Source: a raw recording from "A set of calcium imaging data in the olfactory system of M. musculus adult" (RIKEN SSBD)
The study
In vivo two-photon GCaMP imaging (Olympus FV1000) at several stages of the adult mouse olfactory system, from sensory neurons to mitral/tufted (M/T) cells. The collection was made to compare activity during nasal airflow and during odors at several dilutions.

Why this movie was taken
It is trial 2 at airflow rate 50 (probably mL/min) in field posterior1; the same field was also filmed in other trials and at rates 100, 200 and 300. It shows M/T cell dendrites in olfactory bulb glomeruli; GCaMP (variant and mouse line not recorded) brightens when calcium rises. Both panels show the same 509 x 509 µm field, 1.99 µm per pixel. Left: fluorescence in gray, fixed contrast, lightly smoothed. Right: dF/F against the mean of 0-9 s, 4 µm blur: black no change, red to yellow to white increase, blue to cyan decrease. There are 104 frames, 0.429 s apart, covering 0.0-44.2 s of a 45 s recording, as a 3-frame running mean. Stimulus times are not recorded; onset near 13 s is only inferred from other sampled trials, and the end is unknown. Motion and bleaching are not corrected, detector offset is not subtracted, and single sniffs cannot be resolved; fast flicker or banding may be aliasing.

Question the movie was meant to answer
Does the calcium signal in M/T cell dendrites change during nasal airflow at this rate, and if so where, when and in which direction?

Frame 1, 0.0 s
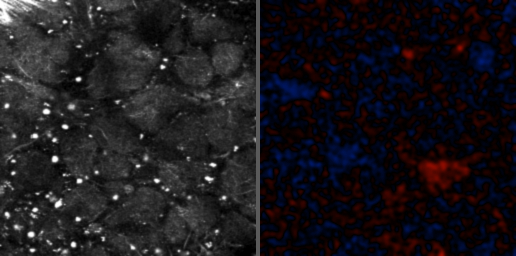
The mitral and tufted cells here are between bouts of drive, their dendrites idling with small, glomerulus-by-glomerulus calcium fluctuations. Each dim, rounded patch of neuropil, some 60–140 µm across, is probably one glomerulus, where apical dendritic tufts receive glutamate from sensory axons that, as known from other work, share one odorant receptor. Darker lanes between them would hold juxtaglomerular cells and vessels. Compact bright spots, mostly in the surround, may be small labelled cell bodies or autofluorescent deposits; the frame cannot decide.

GCaMP reports calcium entering the tufts through synaptic receptors and voltage-gated channels. Local periglomerular and short-axon cells can inhibit the tufts or limit sensory release, so input may raise or lower the signal. Many sensory neurons also respond to mechanical pressure (PMC8007577), so airflow without added odor could engage this circuit. The experiment tests whether a weak flow does so.

In this presumed pre-stimulus frame, one glomerulus lies above its own 0–9 s mean across its whole tuft territory, while several others sit slightly below. Such coherent patches suggest shared spontaneous or breathing-related input rather than pixel noise, though tissue motion could contribute. Because this frame belongs to the baseline, these departures are not airflow responses.

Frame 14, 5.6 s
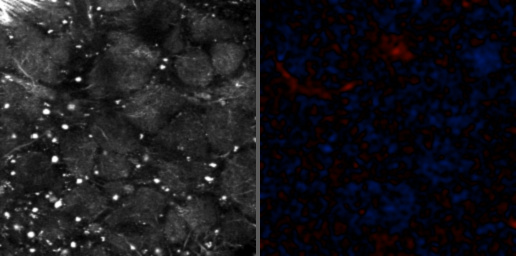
The tufts remain in spontaneous, unsynchronised activity: different glomeruli rise and fall within a second or two, with no field-wide change. The glomerulus that was elevated at the start falls back by 0.9 s and then sits slightly below its mean, as expected when a brief bout of input ends and calcium is cleared. A small round glomerulus goes from below its mean to slightly above at 1.7–2.6 s, and is below again by 5.6 s.

Two signals are finer than a whole glomerulus. Part of one tuft territory moves from below to above its mean by 4.7 s, and a thin, curved process about 150 µm long, below its mean from 0.9 to 4.3 s, is elevated along its length at 5.1–5.6 s. In repeat trials of this field the same process cycles slowly, about every 7–10 s, with no lock to the airflow. That lies within the range of spontaneous vessel-wall motion in mouse brain (PMC12361817), so a process shifting with a nearby vessel is probably a better reading than dendritic spikes, though slow calcium entry is not excluded. The earlier dips need not be inhibition, because later activity raises the baseline mean.

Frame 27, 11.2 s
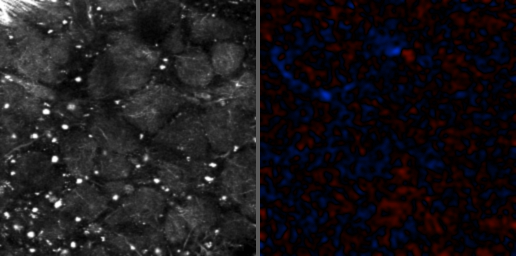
The tufts are still active in brief, separate bouts, and no sustained or field-wide response has begun. The glomerulus that was elevated at 0.0 s rises again across its tuft territory at 6.4 s; another, across the field, starts rising then and is clearest at 6.9–7.3 s. Both are near their means by 8.6 s. A large glomerulus below its mean until about 6.4 s is slightly above it at 8.6 s, fades, and is weakly up again at 11.2 s. Staggered timing argues against one shared drive; each glomerulus probably has its own bursts of excitation, followed by calcium clearance. These need not be sensory: in rats, silencing the olfactory nerve leaves most spontaneous bulb firing intact (PMC3166066).

The curved process stays elevated to 7.7 s, then lies below its mean from 9.0 to 11.2 s, so it is cycling. By 7.3 s its outer part has a decrease alongside the increase, and by 10.3 s a similar pair marks a bright tuft edge. The field as a whole has shifted by less than about 0.25 µm, so any displacement must be local, as beside a vessel changing calibre, or in depth. The faint rise at 11.2 s precedes the inferred onset and resembles baseline fluctuations.

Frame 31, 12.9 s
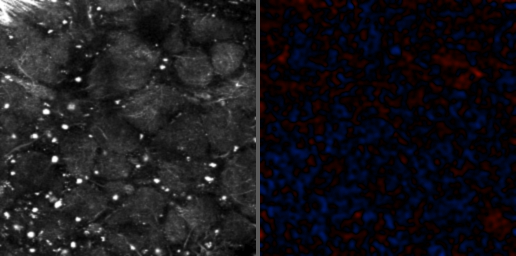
The tufts remain in local, short-lived activity as the inferred airflow onset approaches, with no coordinated response yet. The large glomerulus that was weakly up at 11.2 s loses its rise within about a second, consistent with a small burst followed by calcium clearance. One of two neighbouring small, round glomeruli is faintly elevated from about 12.0 s and still is at 12.9 s, when another patch near the field's edge is also up. That second patch was already faintly up at 11.2 s, so it looks like a recurring fluctuation. Much of the opposite half of the field now sits slightly below its mean, too weakly to tell reduced drive from drift or bleaching.

The curved process loses its decrease by 12.4 s, the rising half of another slow cycle, while increases beside its outer part peak at 12.0–12.4 s and fade. The paired signal at the bright tuft edge weakens too. The tissue as a whole does not shift back over this time, so this is not a general settling. Local movement beside a vessel would still explain it, and nothing requires inhibition to be ending.

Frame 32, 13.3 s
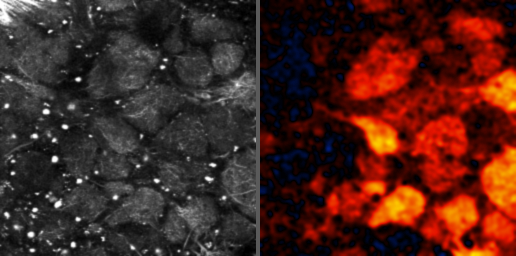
The M/T tufts now respond together: many glomeruli gain calcium within one displayed step, unlike the staggered bursts before. The timing fits the inferred airflow onset, so a shared nasal drive is likely, probably mechanically sensitive sensory axons releasing glutamate. Trace odor or an altered sniff could do the same. The three-frame averaging blurs onset, so the order among glomeruli is unresolved.

The response is selective and graded. Several tufts rise strongly, the large upper glomerulus and a central one moderately, while one lying between strong responders barely changes. Such sharp borders suggest each glomerulus's own input sets its gain. Tufts brighten throughout without paired decreases, arguing against displacement. A process leaving one strong tuft rises too, probably a dendrite sharing its depolarisation.

The small round glomerulus faintly up at 12.9 s hardly responds now while its neighbour does, so its earlier rise was probably spontaneous. Many compact spots stay flat, favouring deposits over active cell bodies. Weak decreases across the field are too close to baseline to call inhibition.

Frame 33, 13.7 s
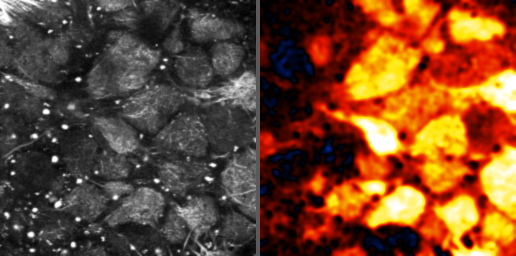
The M/T tufts are still loading with calcium: every recruited glomerulus climbs further, and new ones join at the upper margin. A sustained volley of sensory glutamate, amplified by external tufted cells and dendritic spiking, would do this, although the three-frame averaging stretches any abrupt step into a ramp.

Most glomeruli keep their ranking, with the early strong responders highest and the large upper and central ones following, so they probably differ mainly in drive. The upper-right tuft is an exception: it more than triples in this one step and overtakes several that led it, so its input probably builds later. One beside the right-hand responders still rises least of the recruited tufts. Processes leaving two strong tufts brighten with them, supporting dendritic spread of depolarisation.

The small round glomerulus I called almost silent now rises weakly, so it does respond. Compact spots remain flat inside active neuropil, again favouring deposits.

Much of the left side stays out of the response. There the weak decrease has shrunk to a patch about the size of a glomerulus. It was slightly above its mean at 12.0–12.9 s, so it falls as the others rise; lateral inhibition is possible, although this patch fluctuated as much before.

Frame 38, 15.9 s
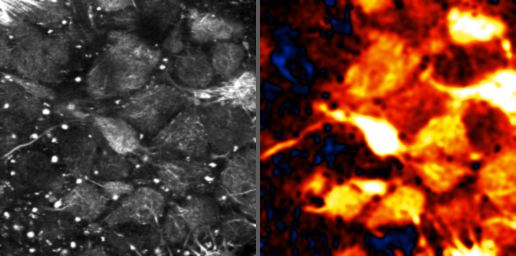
The M/T tufts now divide into fast and slow decliners. Calcium peaks in most glomeruli at about 14.2–14.6 s. By 15.9 s the large upper, central and right-edge tufts keep only about a quarter to two-fifths of their peak, while the spindle-shaped tuft, the bright right-hand tuft and the upper-right one keep roughly 70–85%, a decline hidden where the display is saturated. The weakest responders are close to baseline.

Different glomeruli therefore differ in time course as well as gain. Adapting sensory axons, presynaptic inhibition of glutamate release or periglomerular inhibition could shorten the brief responses. In other work, glutamate reaching M/T dendrites itself ranges from adapting to prolonged (PMC8059884), so input alone could set much of this. The airflow stopping is unlikely: in a trial at higher flow, many of these tufts hold a raised plateau for several seconds more.

A long, thin process running to the stalk of the spindle-shaped tuft brightens while many tufts decline, with no paired decrease. It is separate from the curved process that fluctuated before the response, which lies in another part of the field. It is probably a dendrite of a cell serving the spindle-shaped tuft.

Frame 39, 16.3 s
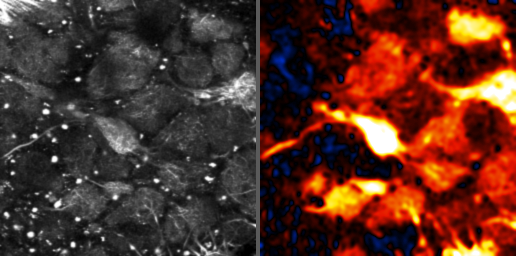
The M/T tufts are now losing calcium almost everywhere at once, as if the shared drive has weakened and clearance outpaces entry. The large upper glomerulus and its neighbours fall by a similar step, and the central one nears baseline. Sensory adaptation, feedback inhibition of release or the end of airflow would all fit; without stimulus times, the decline itself cannot separate them.

The slow decliners are not exempt. The upper-right tuft has now lost about half of its peak signal, the bright right-hand tuft about a third and the spindle-shaped tuft about a fifth, although the last still saturates the display. The responders therefore form a continuum of decay times rather than two classes. The long process approaching the spindle-shaped tuft holds its elevation, supporting their possible link.

As the central glomerulus empties, a few thin, arched strands stay above its neuropil. These are probably individual dendritic branches with stronger or longer calcium entry. The process leaving the right-hand tuft dims alongside it, consistent with shared depolarisation ending in both.

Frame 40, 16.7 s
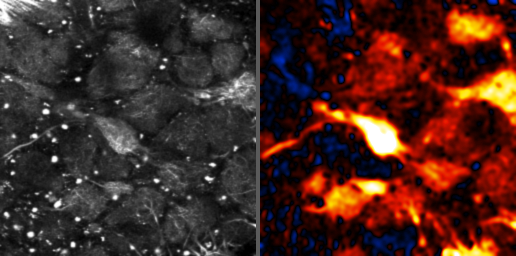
The M/T tufts are still clearing calcium, at different rates. The triangular glomerulus between the spindle-shaped and right-hand tufts loses much of its remaining signal within one displayed step, while the smaller tuft just below it falls less. Even neighbours therefore differ in decay, probably because residual sensory input or local inhibition differs between them.

The bright right-hand tuft is now below half of its peak, whereas the spindle-shaped tuft, still saturating the display, has lost only about a quarter of its own. The long process approaching the spindle-shaped tuft is also still high, at nearly nine-tenths of its maximum. This strengthens the continuum of decay times and keeps the possible link between those two. Along the process leaving the right-hand tuft, the thin far part fades toward background while the base stays high; thin dendrites can clear calcium faster, but a smaller initial rise would look similar.

The large upper glomerulus now keeps its strongest signal in its upper part, so its dendrites may not share input or clearance evenly. The central glomerulus's arched strands fade too, and the scattered dips there are too weak to show inhibition.

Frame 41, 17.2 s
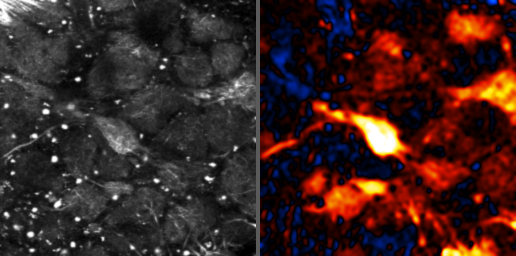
The M/T tufts keep clearing calcium, the slowest responders included. The right-hand tuft drops well below saturation, and the process leaving it dims along its length. The upper-right tuft and the small bright tuft below the spindle-shaped one fall too. The spindle-shaped tuft, whose core still saturates the display, has in fact been falling since its peak at 14.6 s and is now at about two-thirds of it. The long process weakens along its length in the same interval. This agrees with weakening input to all of them, at different rates.

The triangular glomerulus loses most of its remaining signal, leaving a short strand and a spot. These are probably branches with larger or slower calcium signals, as in the central glomerulus earlier. The tuft below it decays more slowly, extending the difference between these neighbours.

The central glomerulus now dips patchily below its mean. An inhibitory undershoot is possible, but drift or noise would look the same at this amplitude.

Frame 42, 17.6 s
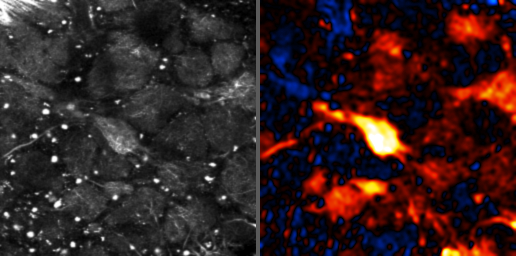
The M/T tufts are still clearing calcium, and the spindle-shaped tuft continues its slow fall: it holds about 60% of its peak when most glomeruli hold less than a fifth. The right-hand tuft falls by a large, fairly even step, and the process leaving it dims too. Such a drop across the whole tuft suggests its dendrites are losing a shared input, with calcium extrusion now exceeding entry.

The tuft below the triangular glomerulus, which had been decaying slowly, now loses much of its signal; its lag behind that neighbour was therefore a delay of about a second rather than a lasting response. The long process approaching the spindle-shaped tuft has fallen since 15.9 s by nearly the same fraction as that tuft, about a third, while another slow tuft lost more than half. Matched decay strengthens the idea that they belong to the same cells, without proving it.

Dips below baseline spread slightly in the central glomerulus and another patch lower down. They appear as neighbouring signals fade, so inhibition, an undershoot or uncorrected drift could all explain them.

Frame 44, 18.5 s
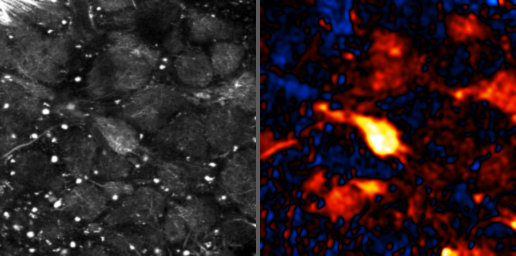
The M/T tufts continue to clear calcium, but more slowly and less uniformly. The spindle-shaped tuft dims further yet remains by far the highest, and the right-hand and upper-right tufts fall in small steps. The tuft below the triangular glomerulus drops almost to baseline, completing its delayed decline.

The large upper glomerulus does not follow: its fall stopped at about 17.2 s, and it now holds about a tenth of its peak. The three repeat trials at this flow show the same low plateau, so a weak, steady input probably persists there, as expected if sensory drive adapts without ending. The glomerulus beside the small bright tuft also levels off.

Along the process leaving the right-hand tuft, the broad signal shrinks to a compact spot, about 8 µm across, that roughly doubles between 17.6 and 18.5 s while the tuft dims. The same spot brightens late in every repeat, so this is probably calcium in a small cell body or dendritic swelling with its own delayed drive, rather than a chance change of focus. The weak dips show no clear growth, giving no new evidence of inhibition.

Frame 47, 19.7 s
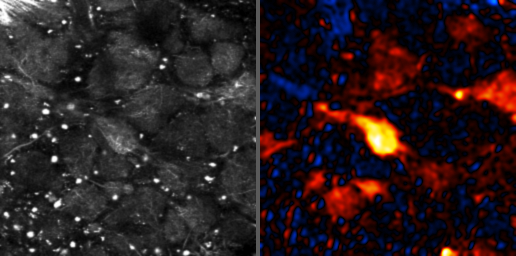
The M/T tufts keep clearing calcium slowly while a few sites go their own way. The spindle-shaped tuft dims steadily and the upper-right tuft a little, but the right-hand tuft stops falling from about 18.4 s and holds a low plateau. The large upper glomerulus eases slightly yet also stays up. Both plateaus recur in the repeat trials, so weak sensory input probably continues to these glomeruli.

The tuft below the triangular glomerulus, the one active at 0.0 s, gains calcium again and is faintly but coherently elevated at 19.3–19.7 s. A weak burst of sensory or local input is likely, as before the response, while the weak signal in a right-edge glomerulus fades.

The long process dims alongside the spindle-shaped tuft. A thin process at the lower-right edge loses its signal within about a second; calcium clearance or slipping out of focus could explain that. The compact spot beside the right-hand tuft brightens by more than half again while that tuft stays flat, so it follows its own calcium rather than the tuft's.

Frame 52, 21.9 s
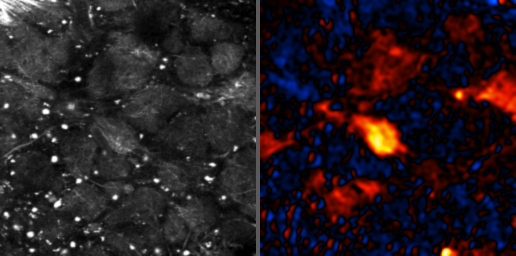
The M/T tufts are still returning slowly toward rest, while weak input persists in places. The spindle-shaped tuft loses its last saturated remnant but remains highest. It dims unevenly, with its left-hand strip staying brighter, so its dendrites may differ in residual calcium entry or clearance. The long process, the upper-right tuft and the small bright tuft below also fade.

The fall pauses from about 21.0 to 21.9 s: the large upper glomerulus, the right-hand tuft and the glomerulus beside the small bright tuft each rise slightly, and the spindle-shaped tuft stops dimming. A brief shared increase in nasal drive, perhaps a deeper breath, would do this. The tuft below the triangular glomerulus peaks at about 20.2 s and subsides on its own, consistent with a separate brief burst. The compact spot peaks then too and is fading by 21.9 s.

The glomerulus just below the spindle-shaped tuft dips more coherently below its mean, and the left small, round glomerulus also sits below its own. Weak dips in this pair recur during this part of the repeat trials, so suppression by active neighbours or reduced input is more likely than random drift, though local blood-volume change is not excluded.

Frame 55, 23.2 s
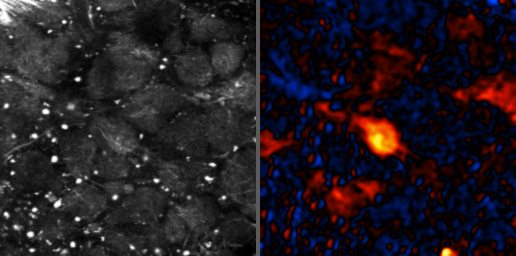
The M/T tufts drift further toward rest, and the low plateaus begin to give way. The spindle-shaped tuft dims steadily but keeps its left-hand strip brightest, so the uneven residual calcium among its dendrites persists. The right-hand tuft, flat until 21.9 s, loses over two-fifths of its remaining signal by 23.2 s, proportionally more than the spindle-shaped tuft. The large upper glomerulus falls by half over the same time. Plateaus in separate glomeruli yielding together suggest that a shared weak input is being withdrawn, rather than calcium simply clearing.

The compact spot beside the right-hand tuft now fades step by step, reaching roughly the level of the adjoining process by 23.2 s. It falls faster than the tuft, having earlier brightened while the tuft was flat. A delayed local calcium signal that has ended would explain this, and no clear paired decrease appears.

The dip below the spindle-shaped tuft becomes shallower. If that glomerulus was being suppressed by its active neighbours, their fading would release it, but a change this small cannot prove it.

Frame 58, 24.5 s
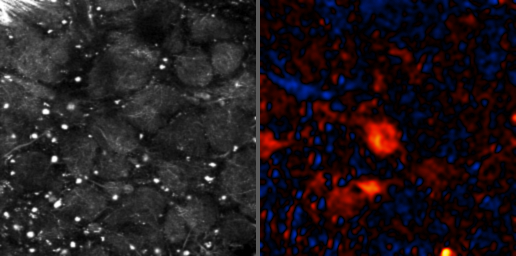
The tufts lose more of their residual drive, and the fall is faster and shared. The right-hand tuft drops from a modest elevation to its baseline between 23.2 and 24.5 s, taking the adjoining process with it. The spindle-shaped tuft nearly halves, its brighter left-hand strip shrinking, while the upper-right tuft fades. This looks like the end of weak sustained input rather than slow clearance. The three repeats at this flow show the same drop, and in a trial at four times the flow much taller plateaus collapse at 23–24.5 s. Airflow ending near 23–24 s is therefore the likeliest cause, though its time is not recorded.

The small bright tuft below goes the other way and about doubles its signal by 24.5 s, with little change in the glomerulus beside it. The repeats show no such doubling at this moment, so this is probably a separate burst of local input. The tuft below the triangular glomerulus is faintly elevated again, suggesting intermittent input.

A narrow oblique band near the left edge, below its mean since about 17 s, stays there without deepening. Its shape does not follow a glomerulus, so a local tissue or focus shift is likelier than inhibition.

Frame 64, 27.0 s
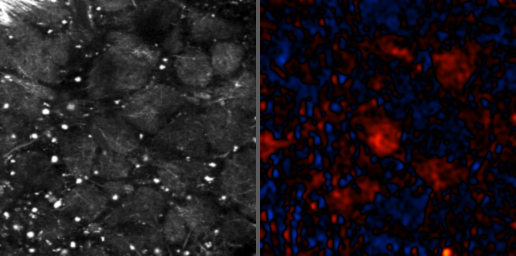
Some glomeruli now activate just as the common drive ends. The left of the two neighbouring small, round glomeruli, a weak responder that had sat below its mean, returns to it by 24.5 s, gains calcium throughout its tuft from 25.3 s and stays up at 27.0 s, while its neighbour remains nearly flat. It does the same at this time in all three repeats and in a trial at higher flow, so this is probably an off-response: release from suppression, or input triggered by the airflow ending. A small glomerulus beyond the left flank of the large upper one also rises briefly at 24.9–25.3 s, in every repeat too.

The tuft below the triangular glomerulus rises at 25.3 s, nearly fades by 26.6 s and is up again at 27.0 s. Its bouts are not timed alike across trials, so they look spontaneous.

The spindle-shaped tuft falls quickly until 25.3 s, then levels off still elevated, so weak input or very slow calcium clearance probably remains. The small bright tuft below it loses its burst first and the adjoining glomerulus fades later, as expected of a brief signal followed by clearance. The oblique dip near the left edge becomes shallower.

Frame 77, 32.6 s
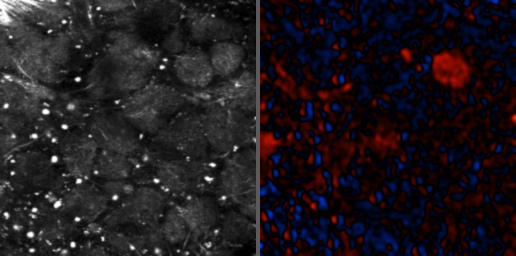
Most M/T tufts are now near rest, but one glomerulus holds its own sustained drive. The left of the two small, round neighbours strengthens by 27.9 s and stays elevated throughout its tuft to 32.6 s, over seven seconds after its rise began. The repeats at this flow show a similar long rise after about 24–25 s, so it is probably a lasting off-response to the airflow ending, carried by persistent sensory or local excitation or by rebound from suppression. Its neighbour rises weakly at 27.9–30.0 s and then fades, so it may briefly share some input.

The spindle-shaped tuft falls almost to baseline by 28.8 s, so weak residual input, not very slow clearance, probably held it up. It rises faintly again at about 30.0 s together with the tuft below the triangular glomerulus, and both fade by 30.9 s. This suggests a weak common input, perhaps breathing-related, though sniffs are unresolved.

Thin strands on the left brighten at 31–33 s. They include the curved process seen before the response, which is rising in another of its slow cycles, so local vessel-related motion remains more plausible than renewed drive.

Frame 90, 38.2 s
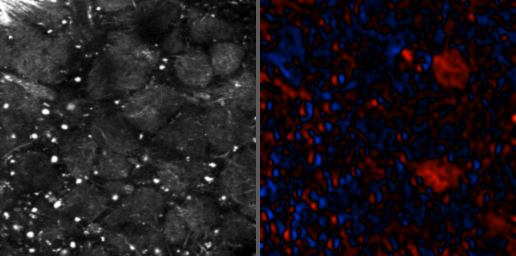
Most M/T tufts stay near rest, while a few glomeruli take up separate bouts of drive. The left small, round glomerulus weakens across its whole tuft at 34.3–35.2 s, recovers by 35.6–36.5 s and eases slightly at 38.2 s, so its sustained drive also waxes and wanes.

At that tuft's lower border, a compact spot appears at 33.5 s, peaks at 34.3–35.2 s and is gone by 37.3–37.8 s. It is the same spot that brightened beside the right-hand tuft at 18–22 s, now active again on its own. A small cell body or dendritic swelling between the two glomeruli fits, and a second, weaker bout at about this time recurs in the repeats. Its opposite timing to the round tuft could hint at local inhibition, but at higher flow both are up together, which argues against a simple link.

About 200 µm away, the tuft below the triangular glomerulus rises faintly at 33.5–34.3 s, subsides, then rises strongly from 37.3 to 38.2 s. A patch near the field's edge rises faintly with it, possibly through shared input. These bouts look spontaneous or breathing-related. A small dip at the upper part of the large upper glomerulus deepens at 36.5–37.3 s, much like its slow swings before the response, so local tissue motion is likelier than inhibition.

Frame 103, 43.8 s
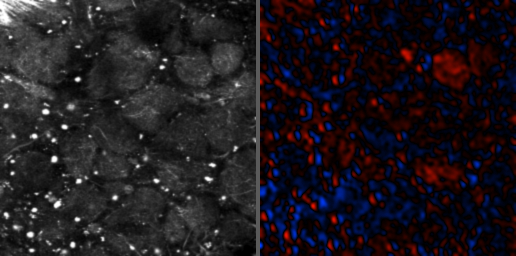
The M/T tufts finish the recording in separate, recurring bouts rather than a renewed common response. The lower glomerulus that rose at 37.3 s peaks near 39.1 s, is almost at baseline by 39.9 s, then gains calcium again from 42.1 to 43.8 s. This fits repeated bursts of input with rapid clearance between them, as it has shown since 0.0 s. The edge patch stays up at 39.9 s and does not clearly rejoin the second burst, weakening my shared-input suggestion.

The left small, round glomerulus dips slightly at 41.2 s and recovers, so its drive still waxes and wanes; its neighbour becomes faintly elevated by 42.9–43.8 s. A glomerulus farther left rises weakly at 41.2–42.9 s, then eases.

Below it, a broad decrease strengthens from 41.2 s. Inhibition is possible, but compact spots carry persistent paired increases and decreases in similar orientation, matching a field shift of about 1 µm that mostly arose during the main response, and bleaching is uncorrected.

Overall, the strong, selective calcium rise from 13.3 s fits airflow. The lower glomerulus's late bouts need not depend on it, whereas the left round glomerulus's long rise, repeated across trials, probably does.

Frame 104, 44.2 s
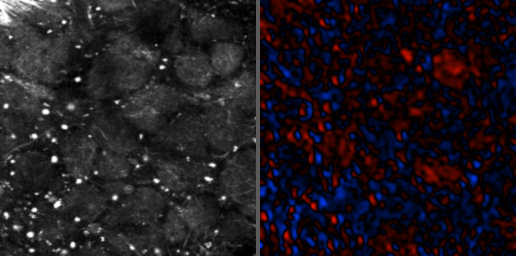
The M/T tufts stay near rest with the same few glomeruli carrying local drive, and little changes in this last step. The left small, round glomerulus and the lower glomerulus both keep calcium above baseline and barely change, so the lower one's second burst is probably at or just past its peak. The faint rise in the right small, round neighbour has already broken up into streaks, so it was either a very brief input or noise; its left neighbour's persistence again argues for separate drive to each tuft.

The central glomerulus gains faint patches, and weak decreases spread along the right side. Both are about as large as ordinary flicker, so they show neither renewed input nor inhibition. Compact spots keep their paired increases and decreases, consistent with residual tissue displacement. The movie therefore ends without a second common response. The shared drop near 23–24.5 s, repeated in the other trials, suggests that the airflow had stopped well before this, so the remaining activity is probably spontaneous or a lasting after-effect.

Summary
M/T cell tufts collect sensory-axon glutamate within glomeruli, local inhibition shapes that input, and GCaMP reports the calcium that follows. Until about 12.9 s, glomeruli rise and fall separately in weak bouts. At 13.3 s many gain calcium together, climb further at 13.7 s and mostly peak at 14.2–14.6 s. The recruitment is graded: some tufts saturate the display, one beside strong responders barely rises, and much of the left side stays out.

Decay then differs among glomeruli along a continuum. Many are near rest by 17.6 s, when the spindle-shaped tuft still holds about 60% of its peak. The large upper and right-hand glomeruli keep low plateaus to about 22 s, then fall together, the right-hand one reaching baseline by 24.5 s; the spindle-shaped tuft follows by 28.8 s. As the drive ends, the left small, round glomerulus rises and stays up. One lower glomerulus has brief bouts from 0.0 s to the end. The field shifts by about 0.7 µm between 14 and 18 s, too little and too late to explain the coherent main response.

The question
Yes: M/T dendritic calcium clearly rises at this flow. The 13.3 and 13.7 s frames, against 0.0–12.9 s, show strong, selective increases filling many tufts, and three repeat trials give the same onset, similar peaks and similar decay. The fall at 23.2–24.5 s also recurs. In one trial at rate 200, most strong responders peak at similar or modestly higher levels but hold much taller plateaus until 23–24.5 s. Airflow from about 13 to 23–24 s fits all of this, though stimulus times are not recorded.

Decreases are weak. Small dips at 18–23 s in two glomeruli, the left small, round one and the one just below the spindle-shaped tuft, recur across trials and recover as the drive ends, so mild suppression is likely; its cause is not shown. Without a breathing record, trace odor or an altered sniff is not excluded.

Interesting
1. Strong responders adapt differently: the right-edge glomerulus is near rest by 17.6 s while the spindle-shaped tuft is still high. At rate 200 mainly the late phase grows. Adaptation of sensory input or local inhibition may be glomerulus-specific. Confidence is high in the difference, low in the cause. Test by imaging sensory axons and M/T tufts together, with and without GABA-B block, at several rates.

2. The left small, round glomerulus responds weakly at 13.7 s, sits below baseline, then rises from about 24.5 s in every trial opened: a probable off-response. The lower glomerulus's bouts, from 0.0 s to 44.2 s, are not timed alike across trials and look spontaneous. Confidence is moderate. Test by varying flow duration; the off-response should move with the end.

3. A compact spot about 8 µm across, beside the right-hand tuft, brightens again from 17.6 s to about 20.2 s while nearby tufts fade, and once more at 33.5–36 s. Other trials at this flow show both bouts, so it may be a small juxtaglomerular cell with delayed drive; onset and offset cells are known there (PMC3578271). Confidence is moderate for a real signal, low for identity. Test with cell-type labels and fast volumetric imaging.

